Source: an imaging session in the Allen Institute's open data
# A perfect score from a quiet cell: superficial motor cortex in a task won by noise

One cell in this mouse's motor cortex was linked to a water spout, and it brought the spout to the mouth on 155 of 155 trials. Yet the cell showed almost no detectable activity of its own. The random flicker of its fluorescence was enough to finish every trial, and the three minutes of rest recorded before the task would have scored just as well.

The session therefore shows the top of motor cortex when reward arrives about every eleven seconds and no neuron has to work for it. Two signals stand out. Most cells dim together after licking, whether or not water comes, and also as a trial starts, in a way that may owe more to blood vessels than to spikes. And one cell, which controlled nothing, brightens while the mouse waits for the spout, much as the controlling cell was meant to.

## The circuit and the experiment

Layer 2/3 of motor cortex combines sensory and thalamic input and passes it to the deeper layers that command movement. Its activity can be reshaped quickly. When one of its neurons is made to drive a reward spout, mice typically raise that neuron's activity within tens of trials. Brief bursts then carry the spout most of the way in the last second, while most neighbours change little (Daie and colleagues, 2026, preprint).

Here, 20 hand-picked cells were imaged 58 times a second, 120 µm below the surface of primary motor cortex, near the top of layer 2/3. The mouse was a six-month-old female whose water restriction had begun two days earlier, so she was probably new to the task. She carried a Cas9 gene-editing transgene, but the records name no edit, fluorescent indicator or cell type. I assume that brightness reports calcium. Each cell's signal also includes light from surrounding fibres, the neuropil.

The task lasted 28.5 minutes. A tone started each trial with the spout 7 mm from its final position. Whenever the chosen, or "conditioned", cell was brighter than a threshold, the spout advanced, faster for greater brightness. It had 10 s to arrive, and a lick then released water. The next trial began after a pause and a brief quiet moment in the cell, a median of 5.4 s later. The spout stayed at the mouth through this wait and withdrew 0.7 s before the tone. The task was made harder twice: the spout's response to brightness was cut to 77% of its starting value at trial 16 and to 40% at trial 43.

The mouse collected 154 of the 155 rewards. On 83% of these her tongue touched the spout before it had arrived, and licking stopped about 1 s after the water. "First lick" below means first contact, because licks into the air went undetected.

## 1. The conditioned cell moved the spout mainly with noise

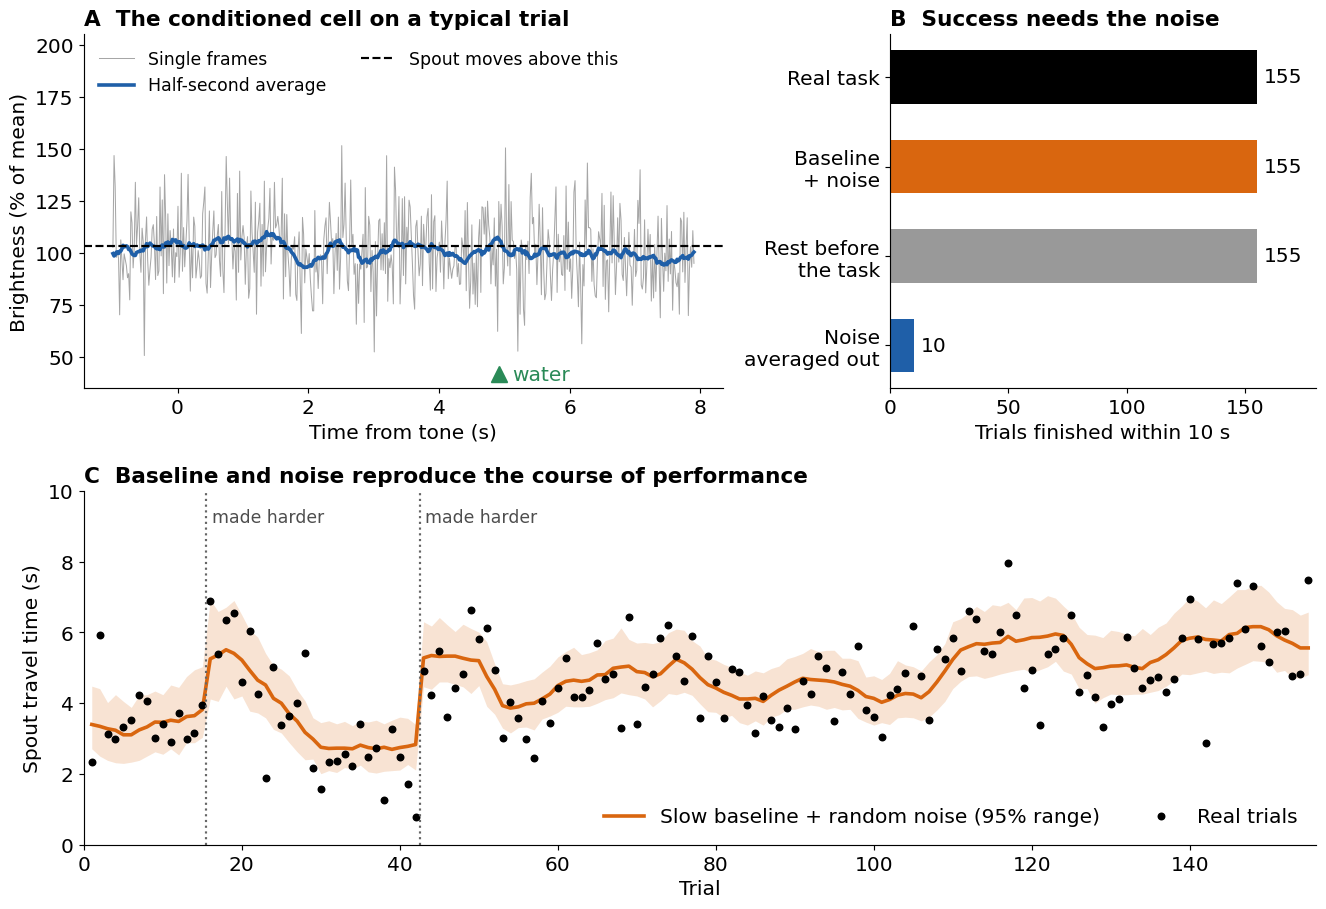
The conditioned cell's brightness jumped by about 18% from frame to frame (panel A). About 95% of its variance had no memory from one frame to the next, as expected when few photons are counted. The slower part, which would contain any calcium signal, varied by only 4% and held no large transients. The threshold sat just 3% above the cell's mean brightness, so 42% of all frames crossed it.

The mechanism is a ratchet. Upward flickers push the spout forward, downward flickers cost nothing, and so even a constant source makes steady progress. An imitation cell made only of the real cell's slow baseline and random noise finishes all 155 trials, in a median of 4.7 s against the real 4.5 s. The real cell, averaged over half a second to suppress the flicker, finishes only 10 (panel B).

A third of trials were faster or slower than noise alone would allow. The cell's slower fluctuations account for many of these, and the rig for others. Its control signal sometimes froze on one value, which supplied over a quarter of the spout's travel on 20 trials.

Timing gave the cell only a slight edge. Shifted to random moments relative to the tone, its signal delivers the spout just 0.1–0.2 s later. In the last second before arrival the cell was 1.7% above its baseline, but trials tend to end on an upswing, which by itself yields 1.1%. The excess did not grow significantly over the session. Both advantages vanish once the cell's dimming after licking, which falls between trials and lowers its baseline, is set aside.

## 2. An apparent learning curve came from the cell's baseline

After the first increase in difficulty, the spout's travel time fell from 6.2 s on trials 16–21 to 2.3 s on trials 29–42 (panel C above). This looks like rapid learning. Over that stretch the conditioned cell brightened by 10%, more than any of its 19 neighbours, whose median change was 1%.

The brightening was not tied to the task, however. It was 9% during trials and 10% between them, when brightness could only delay the next tone. It merely returned the cell to its resting level from before the task, and seven neighbours rose by 5–8% at the same time. After the second increase in difficulty performance got worse, from 4.3 s over the first 20 trials to 5.8 s over the last 20. Baseline, noise and the difficulty setting together reproduce this whole course (r = 0.73 across trials).

Slow wandering was common in this field. Over the session a typical cell's baseline spanned 18% of its mean, and the least steady spanned 46%. Cells wandered in different directions (mean correlation 0.07). The focal plane drifted by an estimated 8 µm, but only in the second half of the session, too late to explain the early brightening. A learned rise in steady firing cannot be excluded, but ordinary wandering is the simpler explanation. My guess is that the circuit had nothing to learn from: when every trial succeeds, reward barely distinguishes one pattern of activity from another.

## 3. Most cells dim after licking, and again as a trial starts

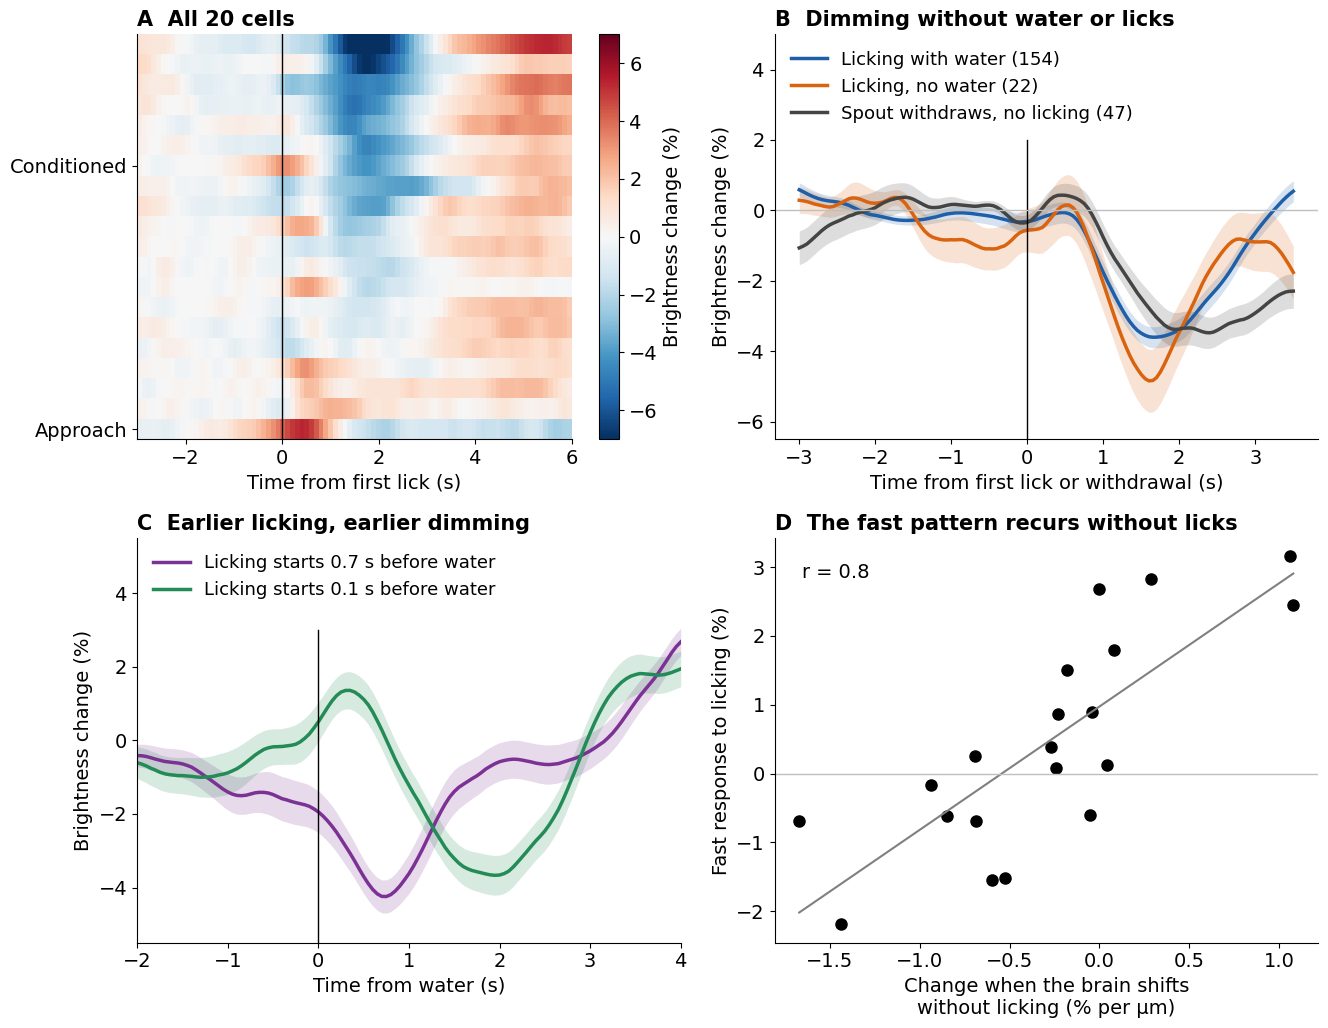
The most widespread task signal was a loss of light. Between 1 and 2.5 s after the first lick, 15 of the 20 cells were significantly dimmer than before it, by a median of 3.2% and at most 6.9% (panel A). The conditioned cell was among them. Only two cells were brighter. The dimming reached half its depth at 1.0 s and its trough at 1.7 s, about when licking had ended. The cells then recovered and were brightest around 5 s, during the wait between trials. The field as a whole dimmed on 124 of the 154 rewarded trials.

Water was not the cause. The mouse made 22 bouts of dry licking, mostly late in the wait between trials, and these dimmed the same 15 cells by 3.7 ± 0.7%, against 3.0 ± 0.3% for rewarded bouts (means and standard errors; panel B). Equally late moments with neither licking nor a new trial brought no dimming (+0.2%). Timing also followed the licking. On trials where it began 0.6 s earlier relative to the water, dimming began 1.0 s earlier (panel C). Measured displacement of the brain accounted for less than a tenth of the drop.

Nor did the cells need a lick. On 47 trials that began at least 5 s after the last lick, they dimmed by 3.0 ± 0.4% after the spout withdrew and the tone sounded (panel B). Over all trials this drop averaged only 0.9%, because after short waits the cells were still recovering from the previous bout. A movement or a rise in arousal may be the common trigger.

The task did not create this pattern. At rest, before any trial, a single fluctuation shared across the field already carried 53% of the cells' variance, once frame noise is set aside. In the task it carried 56%, and cells took part in nearly the same proportions (r = 0.92). Those most involved at rest dimmed most after licking (r = 0.65). Task events seem to trigger a fluctuation that the tissue already produces, perhaps whenever the mouse fidgets.

Two mechanisms could do this. The first is a real fall in activity. In whisker motor cortex, about half of layer 2/3 units reduce their firing within 100 ms of the start of whisking (Sreenivasan and colleagues, 2016). The second is blood. Small movements dilate cortical arteries (reviewed by Zhang and colleagues, 2022), and wider vessels absorb more light. Even cells carrying a fluorescent protein blind to activity brighten or dim by around 1% with running and sensory stimuli (Yogesh and colleagues, 2025).

I favour blood, because the dimming is delayed, smooth, widely shared and indifferent to reward. Against that, it is larger than that published figure, and two cells move the other way. A slow indicator could also make a prompt fall in neuropil activity look late. This session has no activity-independent signal with which to decide.

## 4. Fast lick responses are probably not specific to licking

Before the dimming, 0.2–0.8 s after the first lick, six cells brightened by 1.4–3.3% and three darkened by 1.6–2.0%. Taken at face value, nearly half of this small population is excited or inhibited by licking.

But the brain also slid sideways when licking began, and it slid at other times too, presumably during other movements. How each cell changed during those lick-free slides predicted its fast lick response well (r = 0.8; panel D above). Slides during the earlier rest period predicted it too (r = 0.65). On this evidence the cells should not be counted as tongue-related neurons.

A slide can itself brighten or darken a cell, depending on where its edges lie, but that effect seems too weak here. The shift at licking averaged only 0.3 µm, whereas about 2 µm would be needed, although estimates made once a second understate brief jerks. And when the whole image shifted by about 8 µm, 11 minutes into the task, the cells changed no more than at ordinary moments. The fast responses probably accompany body movement in general, through either neural activity or brief changes of focus.

## 5. One unconditioned cell builds up until the spout arrives

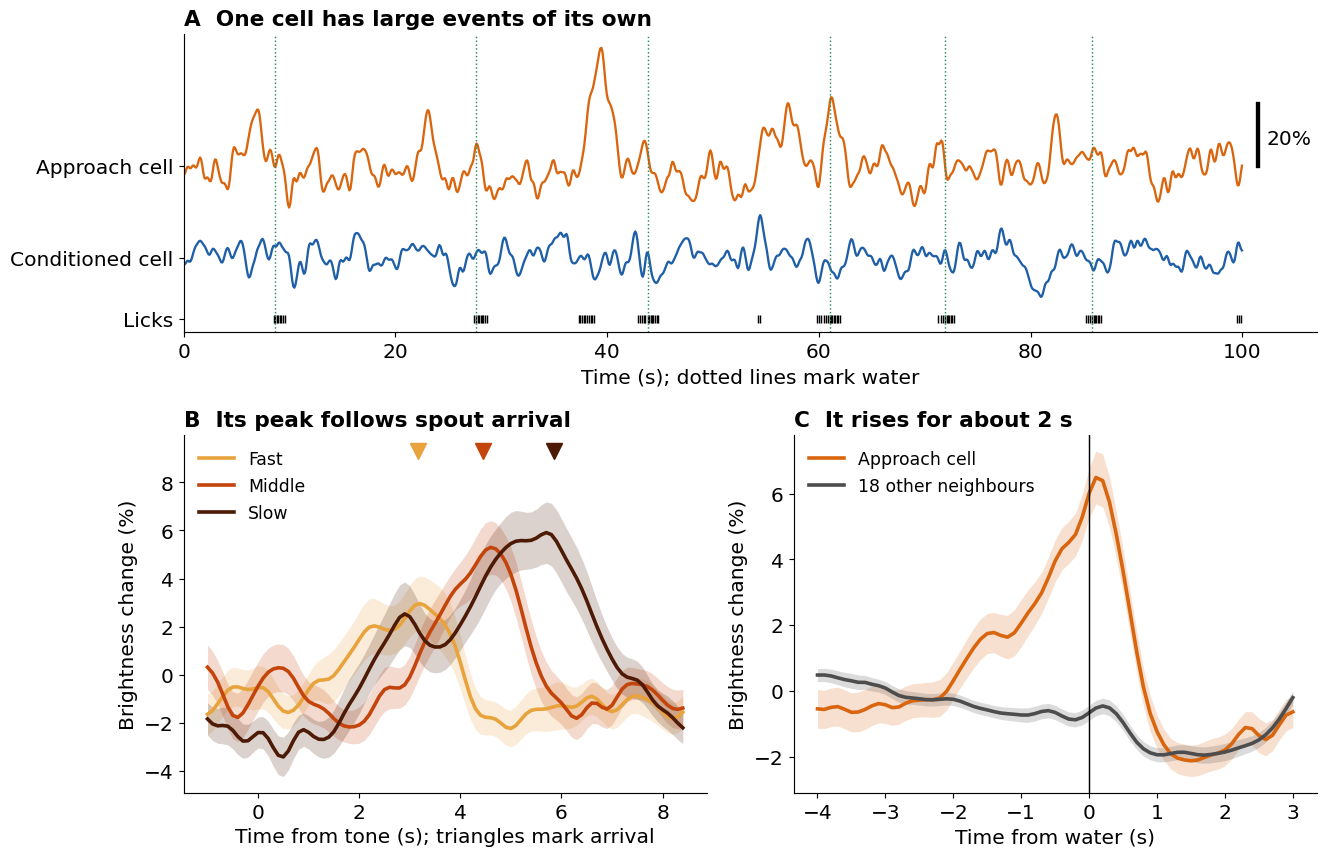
One cell behaved like an independently active neuron, and I call it the approach cell. It alone had a trace dominated by large upward events, reaching 42% above baseline (panel A). It also ignored the shared fluctuation. With frame noise set aside, its mean correlation with the other cells was 0.03, against 0.46 for the average pair.

Of its 64 events above 15%, 43 peaked between 1.5 s before and 1 s after the spout arrived. That is 67% of the events in 23% of the time. On average the cell began to rise about 2 s before the water, peaked at 6–7% just after delivery, and was back down within a second (panel C). This smooth ramp is an average over irregular events, and the cell rose on only 69% of trials.

Its peak moved with the spout. On fast, middling and slow trials the spout arrived 3.2, 4.5 and 5.9 s after the tone, and the cell peaked at 3.2, 4.6 and 5.7 s (panel B). Unlike the conditioned cell, it could not produce this alignment by ending the trial itself. The rise, however, followed time spent waiting. The cell gained about 1.3% for each second after the tone, and spout position, though closely linked to time, explained nothing further. Just before licking it stood 1% above baseline on fast trials and 6% above on slow ones.

Tongue contact does not explain the rise. Over all trials the cell was already up by 3.0% in the 0.7 s before the first lick, and 2.2% remained after allowing for everything it shared with the other 19 cells. Dry licking raised it by only 0.3 ± 1.3%, against 4.1 ± 0.7% around rewarded licking, although one of its largest events did follow a dry bout (panel A). On the single trial when the mouse failed to lick in time, the cell still rose by 20% as the spout arrived. It also brightens when the brain shifts, so part of its peak during licking may reflect movement.

Frontal cortex is known to ramp up before timed movements (Yang and colleagues, 2025). This cell may carry such a preparatory signal, which grows with the wait and ends once the spout is there. Its activity did not predict how early the mouse licked, however (rank correlation 0.00). An unseen movement of the paws, whiskers or tongue could equally be what it follows.

## 6. Each cell keeps its pattern, and many are needed to read the trial

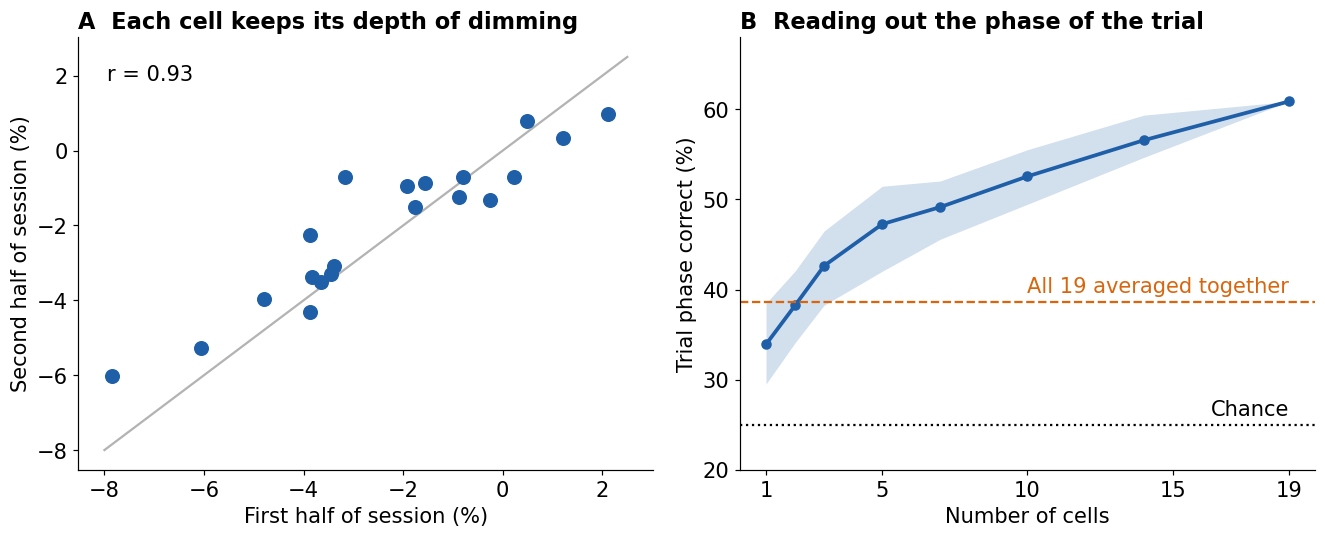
Despite their wandering baselines, the cells kept their responses. A typical cell's time course around licking correlated at 0.87 between the two halves of the session, essentially the same as between alternate trials (0.88). Cells that dimmed deeply early on still did so later (r = 0.93; panel A). The approach cell's response was 5.3, 6.9, 6.2 and 5.7% in successive quarters. The fast lick responses were somewhat less stable (r = 0.76).

Single cells said little about any one moment. One second of signal can be assigned to one of four phases: approach, drinking, the trough after drinking, or waiting. On held-out trials, with chance at 25%, one cell gave the right phase 34% of the time. Five cells gave 47%, ten gave 53%, and all 19 unconditioned cells gave 61%, with no plateau yet (panel B).

Averaging those 19 into one signal gave only 39%, so differences between cells carry much of the information. That need not mean a neural population code. Accuracy stayed at 60% without the approach cell, the one convincing active neuron. A cell's fixed position relative to blood vessels and to the direction of brain movement would also give it a stable, individual signature.

## 7. The previous trial leaves a tail but little sign of memory

When rewarded licking bouts came about 8 s apart, the dimming measured 3.7%. When they came about 14 s apart, it measured 2.2%. This resembles facilitation, but the cells fell to nearly the same floor in both cases, 3.4% and 3.1% below their running baseline. What differed was the starting point. After a short interval the cells were still in the bright phase that follows the previous bout. A slowly relaxing response, vascular or neural, is enough to explain it.

Other carry-over was absent. Neither the depth of dimming nor the approach cell's response predicted its own size on the next trial (both correlations below 0.1). Fast trials did follow fast trials (0.50), but this fell to 0.08 once the conditioned cell's baseline and the difficulty setting were taken into account. With only one unrewarded trial, the effect of failure is unknown.

## What this session shows

In this one mouse, perfect performance came without evidence that cortex had gained control of the conditioned cell. Nineteen of the 20 cells showed mostly small, shared changes, which followed licking and the start of a trial and did not need reward. Whether so few cells had large events because of sparse firing, weak labelling or an unusual cell type cannot be told from these data.

The exception suggests that superficial motor cortex can carry a signal that builds during the wait for reward, or follows a movement made while waiting, even when that signal earns nothing. Had the spout been linked to that cell, its rise before reward could easily have been taken for learned control.

